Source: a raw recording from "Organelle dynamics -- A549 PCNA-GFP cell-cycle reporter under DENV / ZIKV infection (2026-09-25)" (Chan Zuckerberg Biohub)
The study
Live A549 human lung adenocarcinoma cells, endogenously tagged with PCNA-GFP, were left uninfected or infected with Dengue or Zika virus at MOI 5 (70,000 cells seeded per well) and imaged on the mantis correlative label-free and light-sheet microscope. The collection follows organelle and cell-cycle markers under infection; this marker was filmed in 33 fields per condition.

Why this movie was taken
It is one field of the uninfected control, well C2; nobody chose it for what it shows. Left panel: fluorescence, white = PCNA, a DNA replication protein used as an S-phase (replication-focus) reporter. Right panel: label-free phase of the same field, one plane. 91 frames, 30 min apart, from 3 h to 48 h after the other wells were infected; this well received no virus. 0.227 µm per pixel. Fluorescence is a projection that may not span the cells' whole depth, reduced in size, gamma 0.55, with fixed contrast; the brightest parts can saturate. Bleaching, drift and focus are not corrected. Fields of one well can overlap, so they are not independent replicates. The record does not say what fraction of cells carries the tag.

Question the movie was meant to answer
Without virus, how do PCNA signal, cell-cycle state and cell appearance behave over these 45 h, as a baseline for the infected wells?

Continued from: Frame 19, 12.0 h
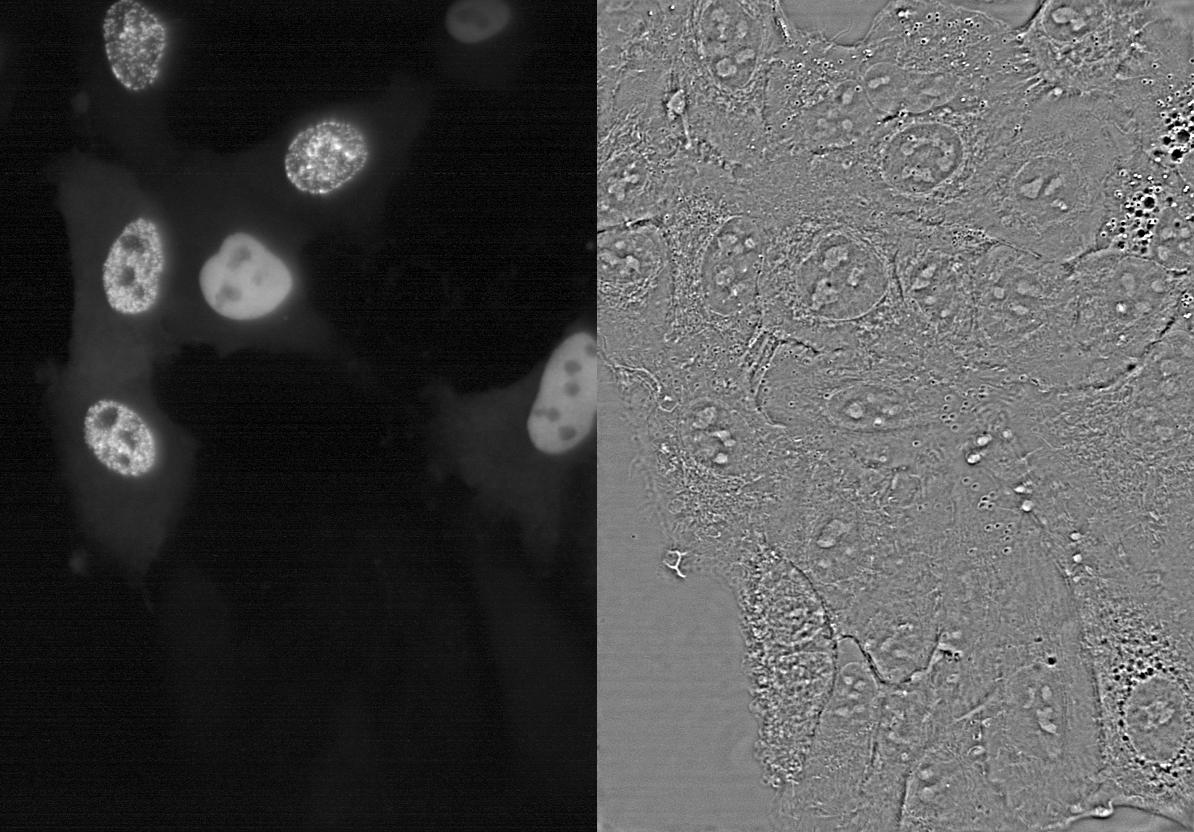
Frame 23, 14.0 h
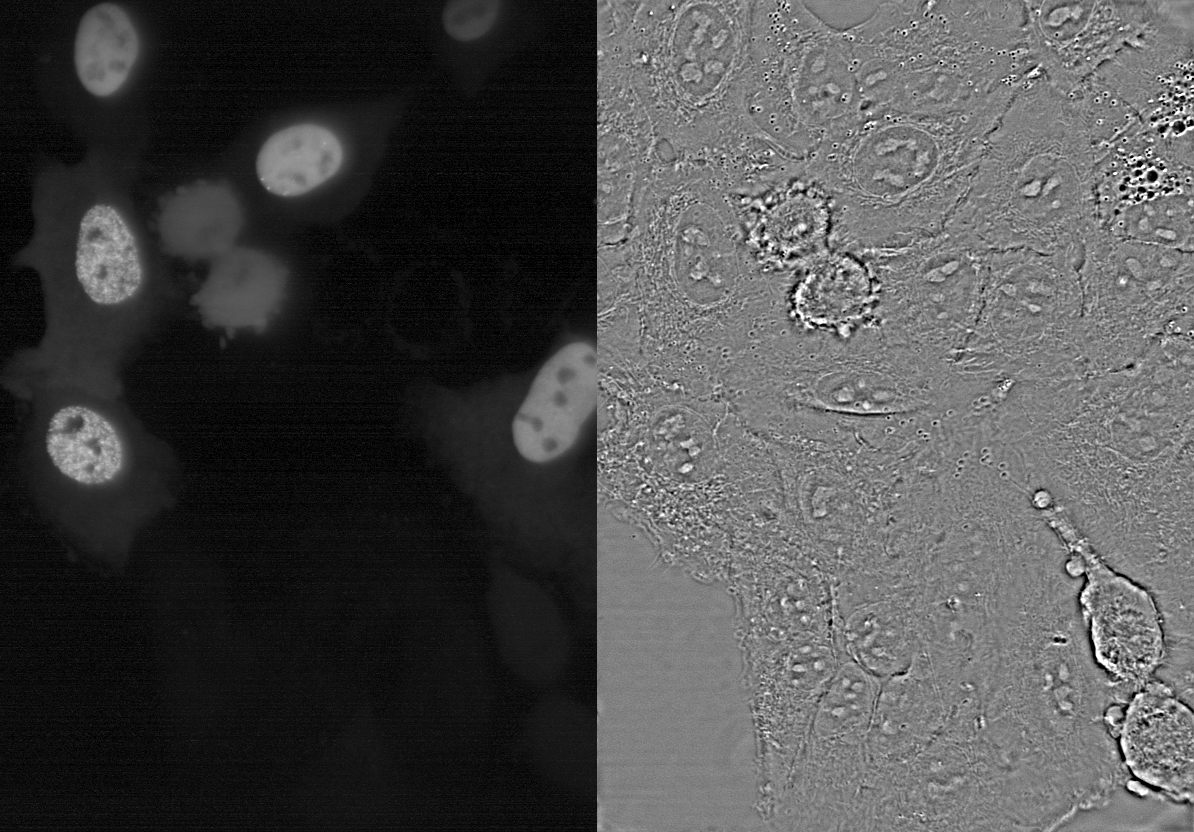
The lower replicating cell has completed G2 and divided. Its PCNA stayed in a smooth nucleus through 13.0 h, then filled the contracted, spindle-shaped cell by 13.5 h, so the nuclear envelope had broken down. By 14.0 h two round daughters are blebbing, with PCNA still largely diffuse, so nuclear import has barely begun. G2 lasted about 3 h, and envelope breakdown to two daughters at most about 1 h.

Both upper cells finished S phase after at least 9.5–10 h. PCNA gathered into coarse foci, then dispersed by 13.0 h in the uppermost nucleus and 13.5 h in the other, where a few rim specks mark the last replication sites. The early-S sisters remain densely granular.

A droplet-rich cell low in the patch contracted, rounded and became two bodies, very probably dividing. The far nucleus has stayed smooth for 11 h, far beyond this neighbour's G2, so long G1, quiescence or G2 arrest are now likelier than ordinary G2.

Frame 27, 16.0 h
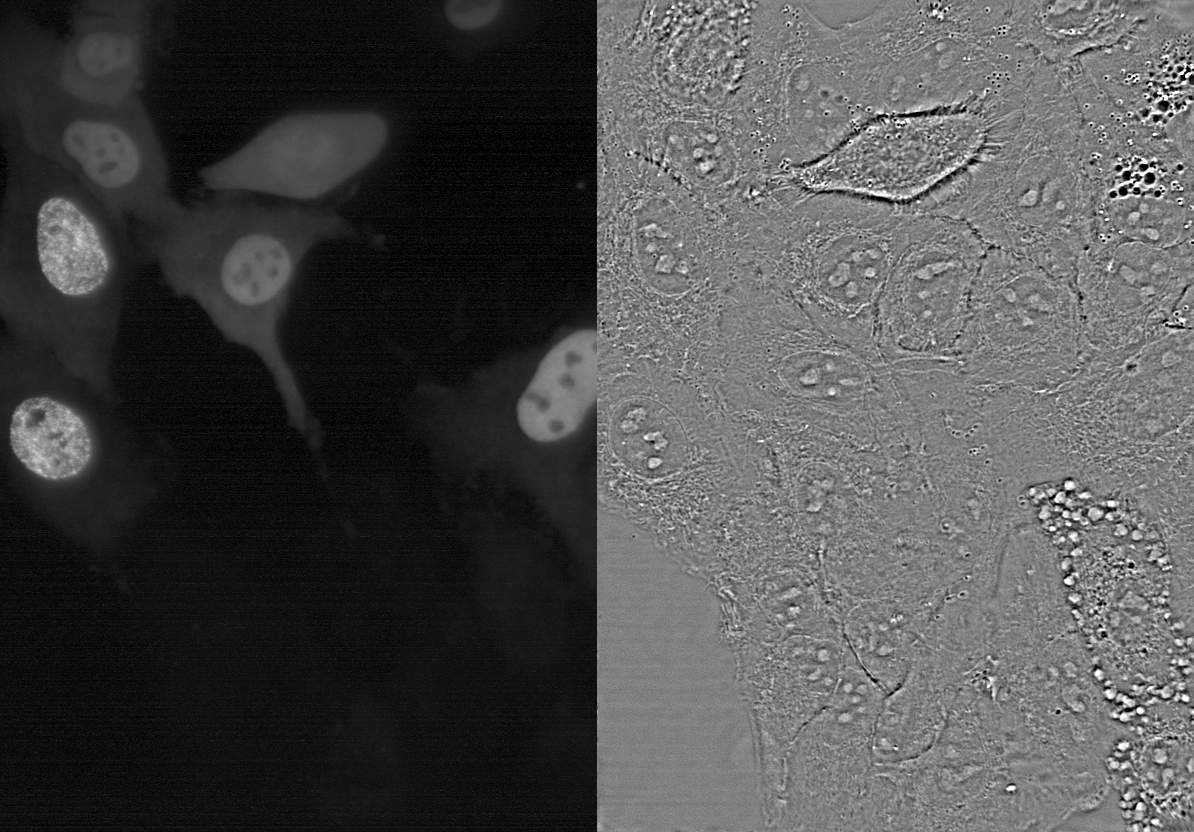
Both upper cells, the last of the original replicating trio to finish S phase, have now entered mitosis. The uppermost released its PCNA and rounded by 15.0 h, became blebbing bodies by 15.5 h and shows a nucleus refilling by 16.0 h, fitting division with one daughter partly out of view. Its neighbour kept one or two rim specks to about 15.0 h and then by 16.0 h contracted over retraction fibres with PCNA throughout the cell, so its nuclear envelope has broken down. Timed from the collapse of the late-S clusters to envelope breakdown, G2 lasted about 2–2.5 h in these two cells, slightly less than the 3 h or so of the lower cell. The last specks lingered for most of that time, so a little replication or repair may continue, or PCNA may unload slowly, after the bulk of S phase is over.

The lower cell's daughters imported PCNA within 30 min and entered G1 with smooth nuclei; one moved toward the patch interior's upper side, the other extended a long process. The droplet-rich pair flattened with nuclei, confirming division, though its bleb fringe persists. The early-S sisters are turning patchier, approaching mid S; the far nucleus is unchanged.

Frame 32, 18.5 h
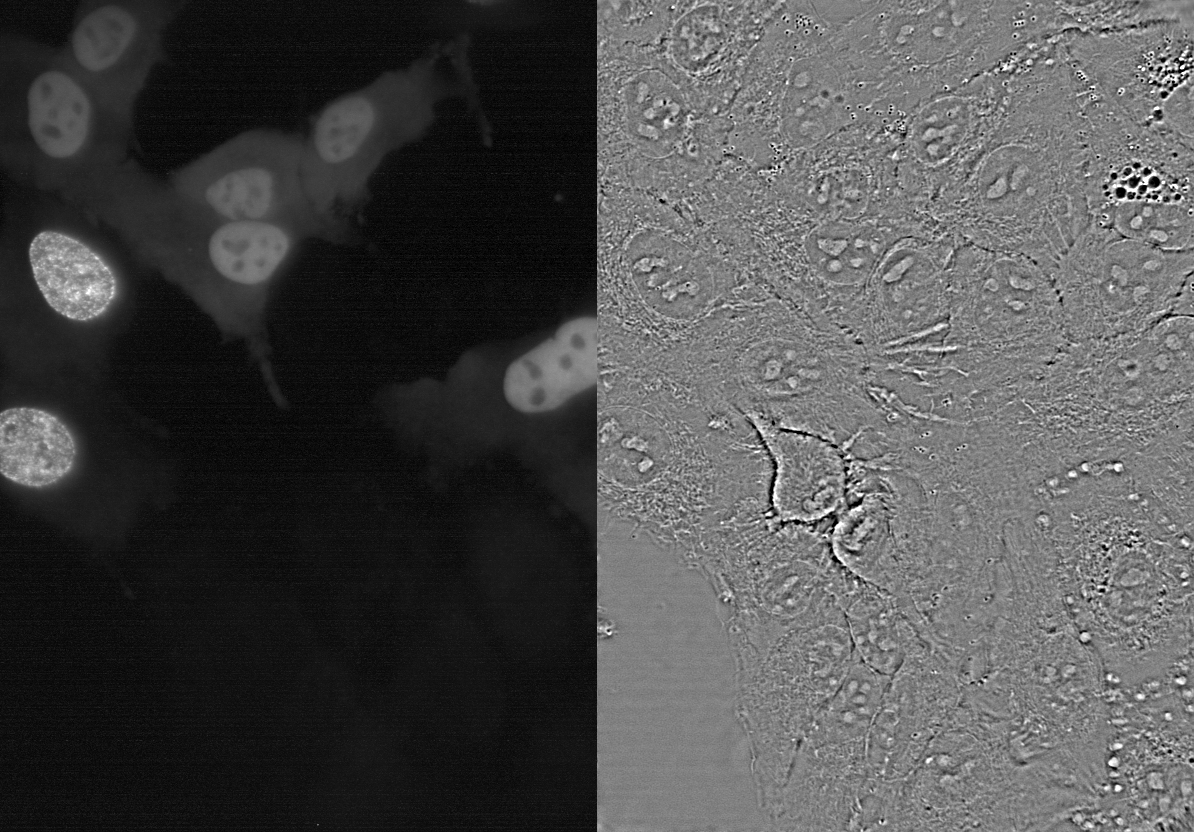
The upper cell caught in mitosis at 16.0 h has completed division, so four of the five nuclei first staged have now divided. A cleavage furrow pinched it into two lobes by 16.5 h, with PCNA still spread through both. By 17.0 h the blebbing daughters were flattening and PCNA was already concentrating in new nuclei, showing that re-formed envelopes were importing it. By 18.5 h both nuclei are smooth around dark nucleoli, as in early G1. One daughter crawls away behind a long protrusion, while the other stays against its G1 neighbour.

The lower cell's daughters remain focus-free about 4.5 h after division, close to the earlier sisters' G1 length. Those edge sisters still replicate after at least 8.5 h. The upper one now has brighter clusters and a beaded rim, supporting mid S.

An untagged cell near the free edge contracted at 18.0 h and is two apposed bodies at 18.5 h, very probably daughters. The droplet-rich cell's bleb fringe is thinning as it flattens, arguing against death. The far nucleus is unchanged.

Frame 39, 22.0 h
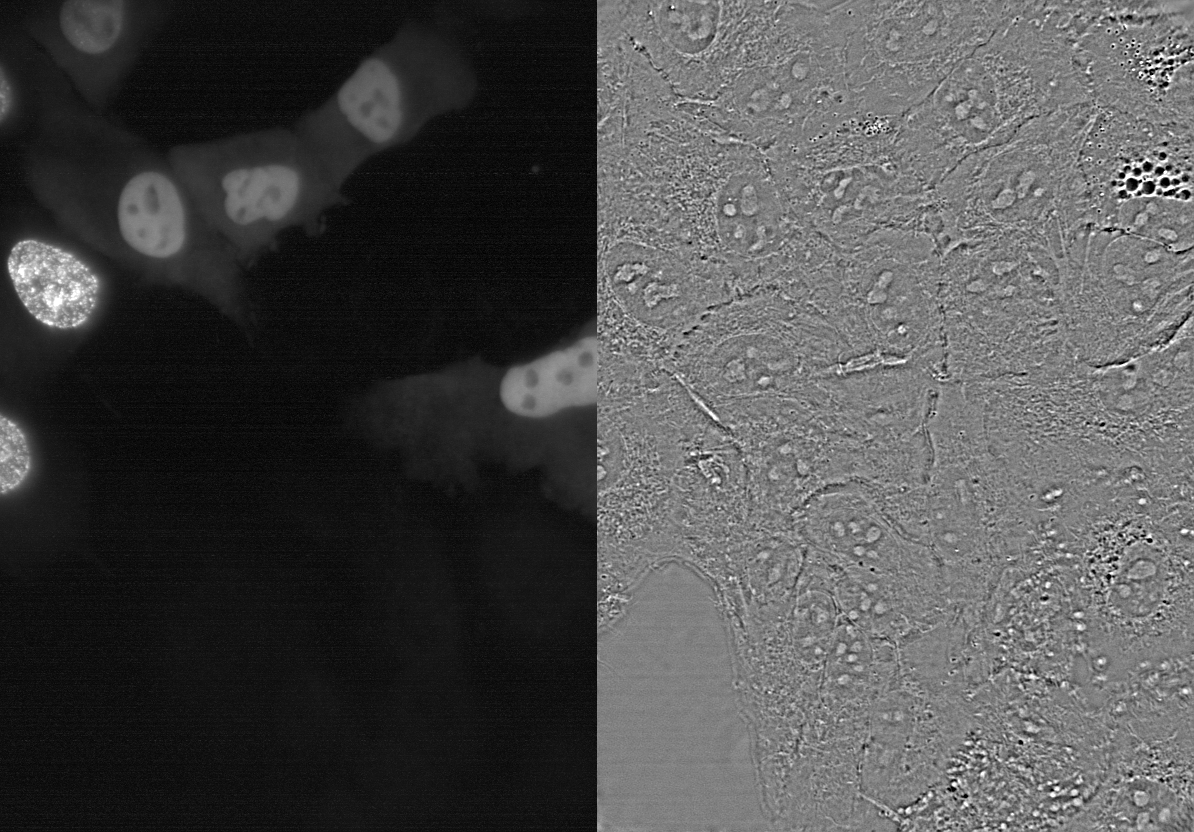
The edge sisters are now advancing into mid-to-late S phase after at least 12 h of replication. In the upper sister, PCNA has collected since about 20 h into brighter internal clusters along a beaded rim, as expected when replication moves to heterochromatin; the lower, partly out of view, also looks coarser. The upper parents were already replicating when first seen, so their 10 h was a minimum and cannot show whether these sisters are slower.

The central trio of postmitotic cells stays focus-free, even as two nuclei separate by migration. One comes from the 14.0 h division, so its G1, at about 8 h, already exceeds the edge sisters' 5 h. The uppermost nucleus looks faintly grainy, possibly S entry, but this needs confirmation.

The free-edge pair had flattened by 19.0 h, confirming division. Lower in the patch, two cells divided in turn: one rounded at 20.0 h and was two granular bodies by 20.5 h, the other rounded at 21.0 h and was paired by 21.5 h. Both showed faint diffuse signal while round, with a darker bar across the second as at a metaphase plate. Rounding probably concentrated a weak PCNA signal, although autofluorescence is possible. The far nucleus remains smooth after 19 h.

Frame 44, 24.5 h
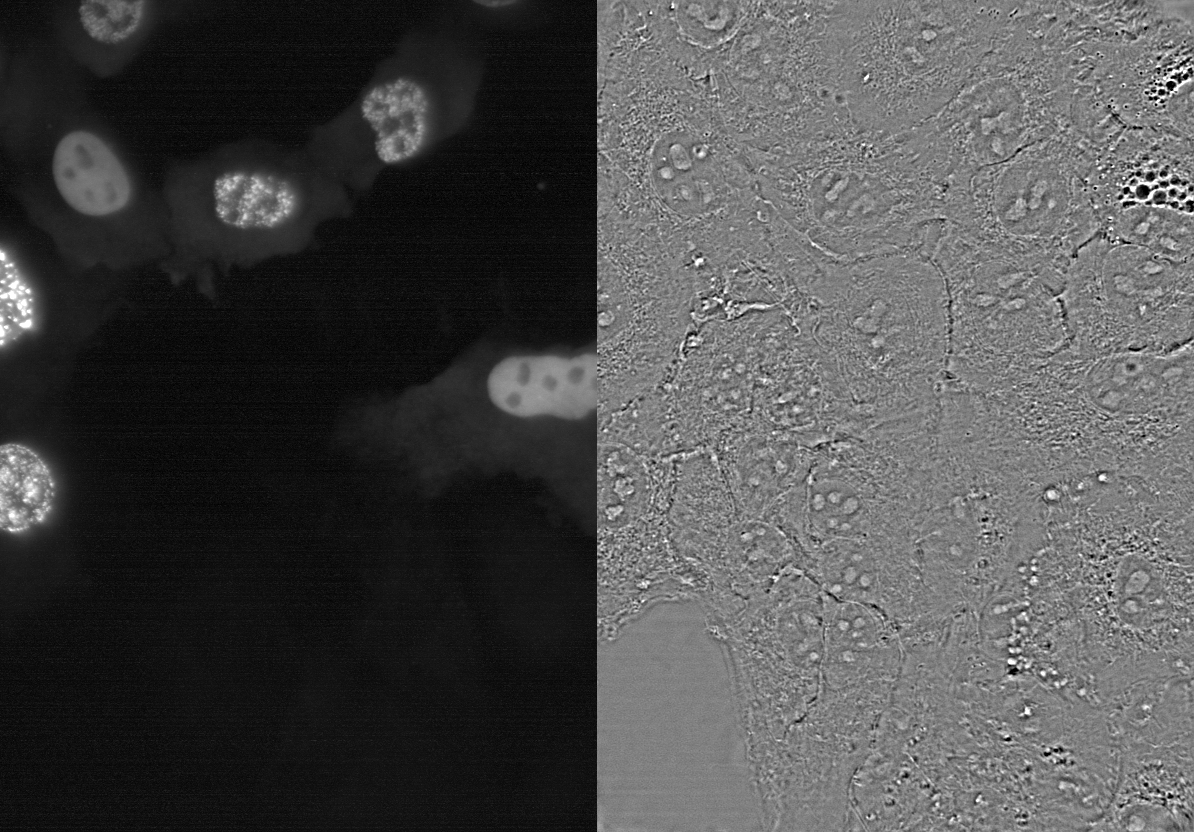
Three postmitotic cells have entered S phase, loading PCNA at many early replication sites. The uppermost nucleus's faint grain became clear foci by 23.5 h, confirming the S entry suspected at 22.0 h. The migrating cell changed from smooth to focal between 23.0 and 23.5 h, and its lobed neighbour first looked grainy at 24.0 h and was full of foci by 24.5 h. If these last two are sisters from the 16.5–17 h division, as their earlier paths suggest, G1 lasted about 6.5–7.5 h. The adjacent oval nucleus, probably from the 14.0 h division, remains smooth after more than 10 h, so G1 length varies widely without virus.

The upper edge sister's coarser, brighter PCNA clusters indicate late S after about 14.5 h; its lower sister lags slightly.

An untagged cell rounded over retraction fibres by 23.5 h, with a central bar consistent with a metaphase plate. By 24.5 h two flat nuclei occupy its place, supporting division. The far nucleus stays smooth after 21.5 h.

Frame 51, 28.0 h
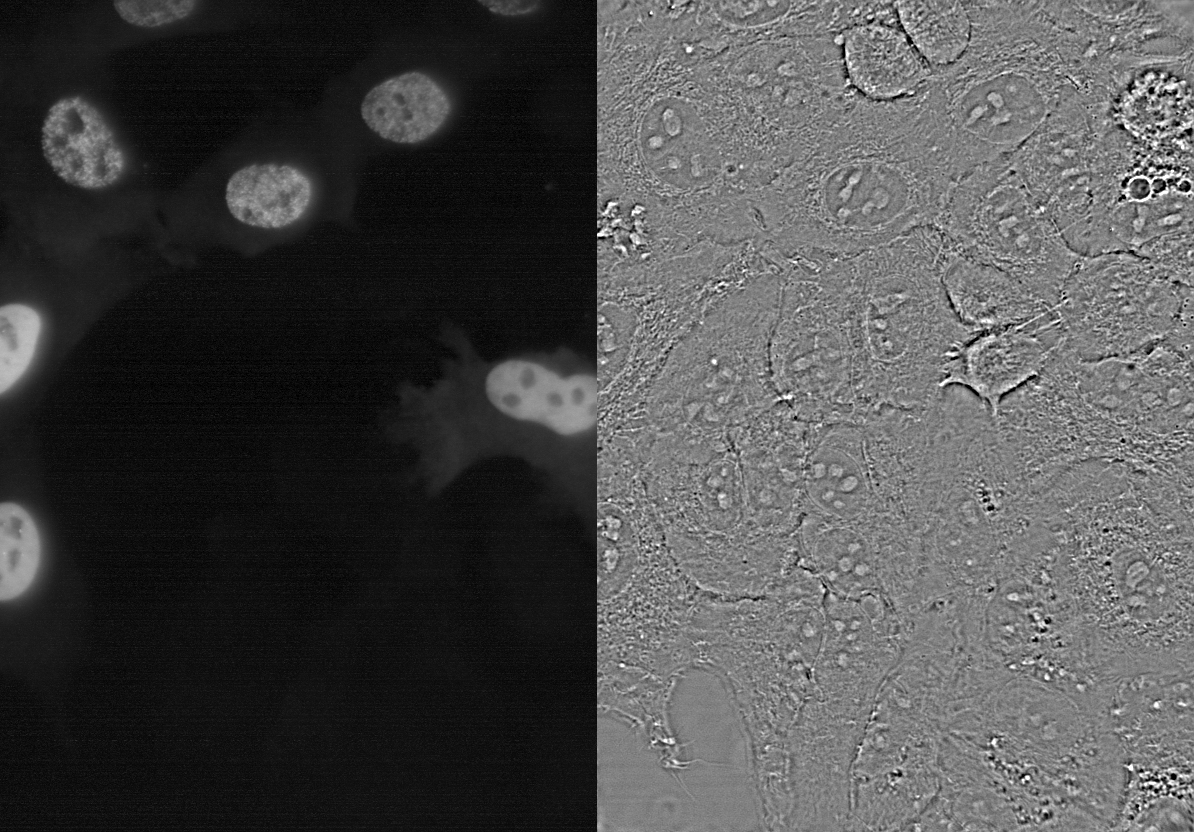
Both edge sisters have finished S phase about 15 and 17 h after entering it at 10 h. The upper one went from coarse PCNA clusters to a nearly smooth nucleus between 24.5 and 25.0 h. The lower kept discrete late-S foci to 26.5 h and lost all but a few specks by 27.0 h; some specks remain at 28.0 h. Both nuclei stay bright, so PCNA was probably released from DNA rather than degraded as they entered G2.

The oval nucleus near the upper cells has now started S: smooth at 27.0 h, full of foci by 27.5 h. Its path traces back to the 14.0 h division, so its G1 lasted about 13 h. The migrating cell and its lobed neighbour are still replicating, but their foci have become finer and more even while the nuclei fill out.

Untagged neighbours divide in a burst. One rounded at 26.5 h and was two flattening cells by 27.0 h. Three more had rounded by 27.5 h, one with a central bar like a metaphase plate; by 28.0 h two were paired bodies and the third had flattened. A droplet-rich far-side cell is rounded and rough, so mitosis or stress remains open. The smooth far nucleus persists after 25 h, although its cell's lamella has retracted raggedly.

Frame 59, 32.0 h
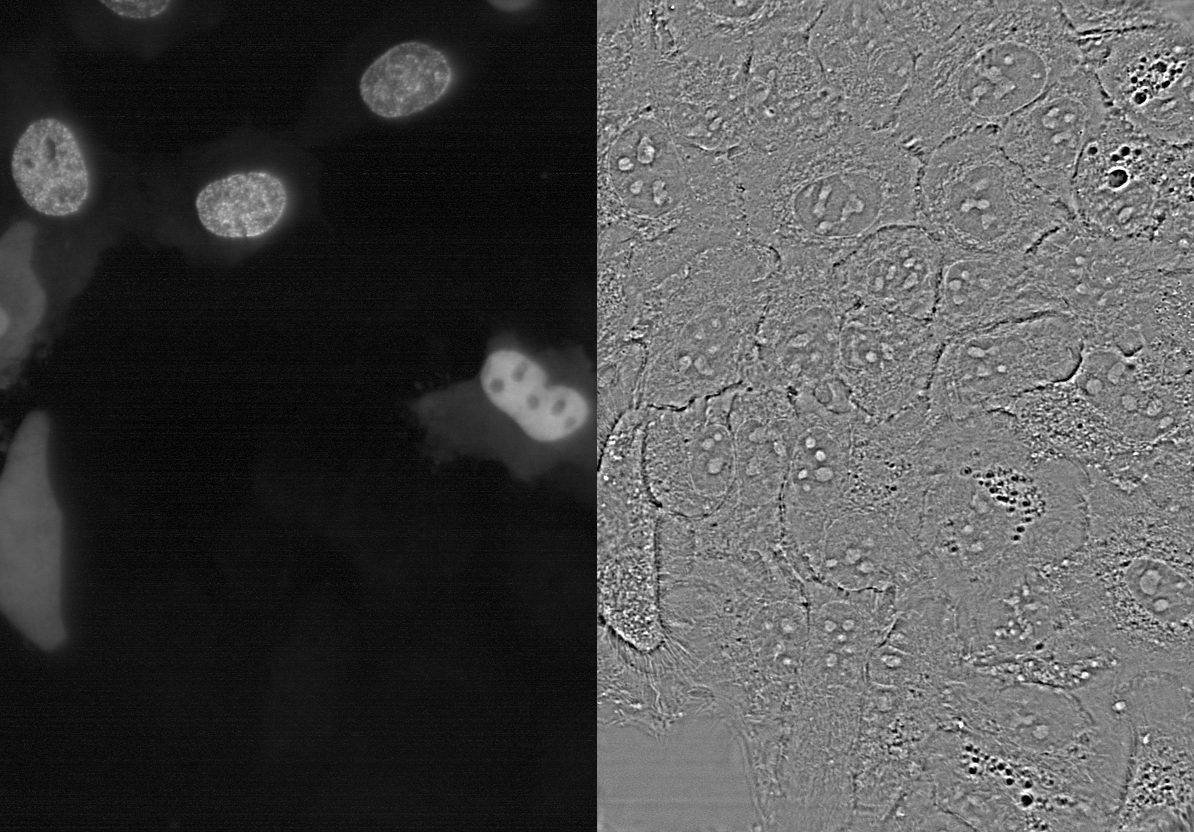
Both edge sisters have left G2 and reached mitosis. The upper kept PCNA in a smooth nucleus to 29.0 h, and by 29.5 h it was a rounded cell filled with diffuse PCNA, so its envelope had broken down. A blebbing cell at 30.0 h shows PCNA regathering in a nucleus by 30.5 h, fitting mitotic exit with the other daughter out of view. The lower sister stayed nuclear until 31.5 h, then by 32.0 h contracted to a spindle over retraction fibres with PCNA throughout. From the collapse of the late-S clusters to envelope breakdown, G2 thus lasted about 4.5–5 h, longer than the 2–3 h of the three parents timed the same way, and their cycles took about 24.5 and 27 h from birth to envelope breakdown.

The three central S-phase nuclei are acquiring PCNA-rich patches and beaded rims, clearest in the middle one, as they approach mid S.

The 28.0 h pairs flattened, supporting division. Two more untagged cells divided around 30 h, one after showing a metaphase plate. The droplet-rich cell rounded at 28.0 h was flat by 28.5 h, and a second droplet-rich cell rounded at 30.5 h and was flat by 31.5 h, so carrying droplets does not stop cells rounding and respreading, probably through mitosis. The far nucleus remains smooth after 29 h; its pinched, two-lobed outline raises possible binucleation or polyploid arrest.

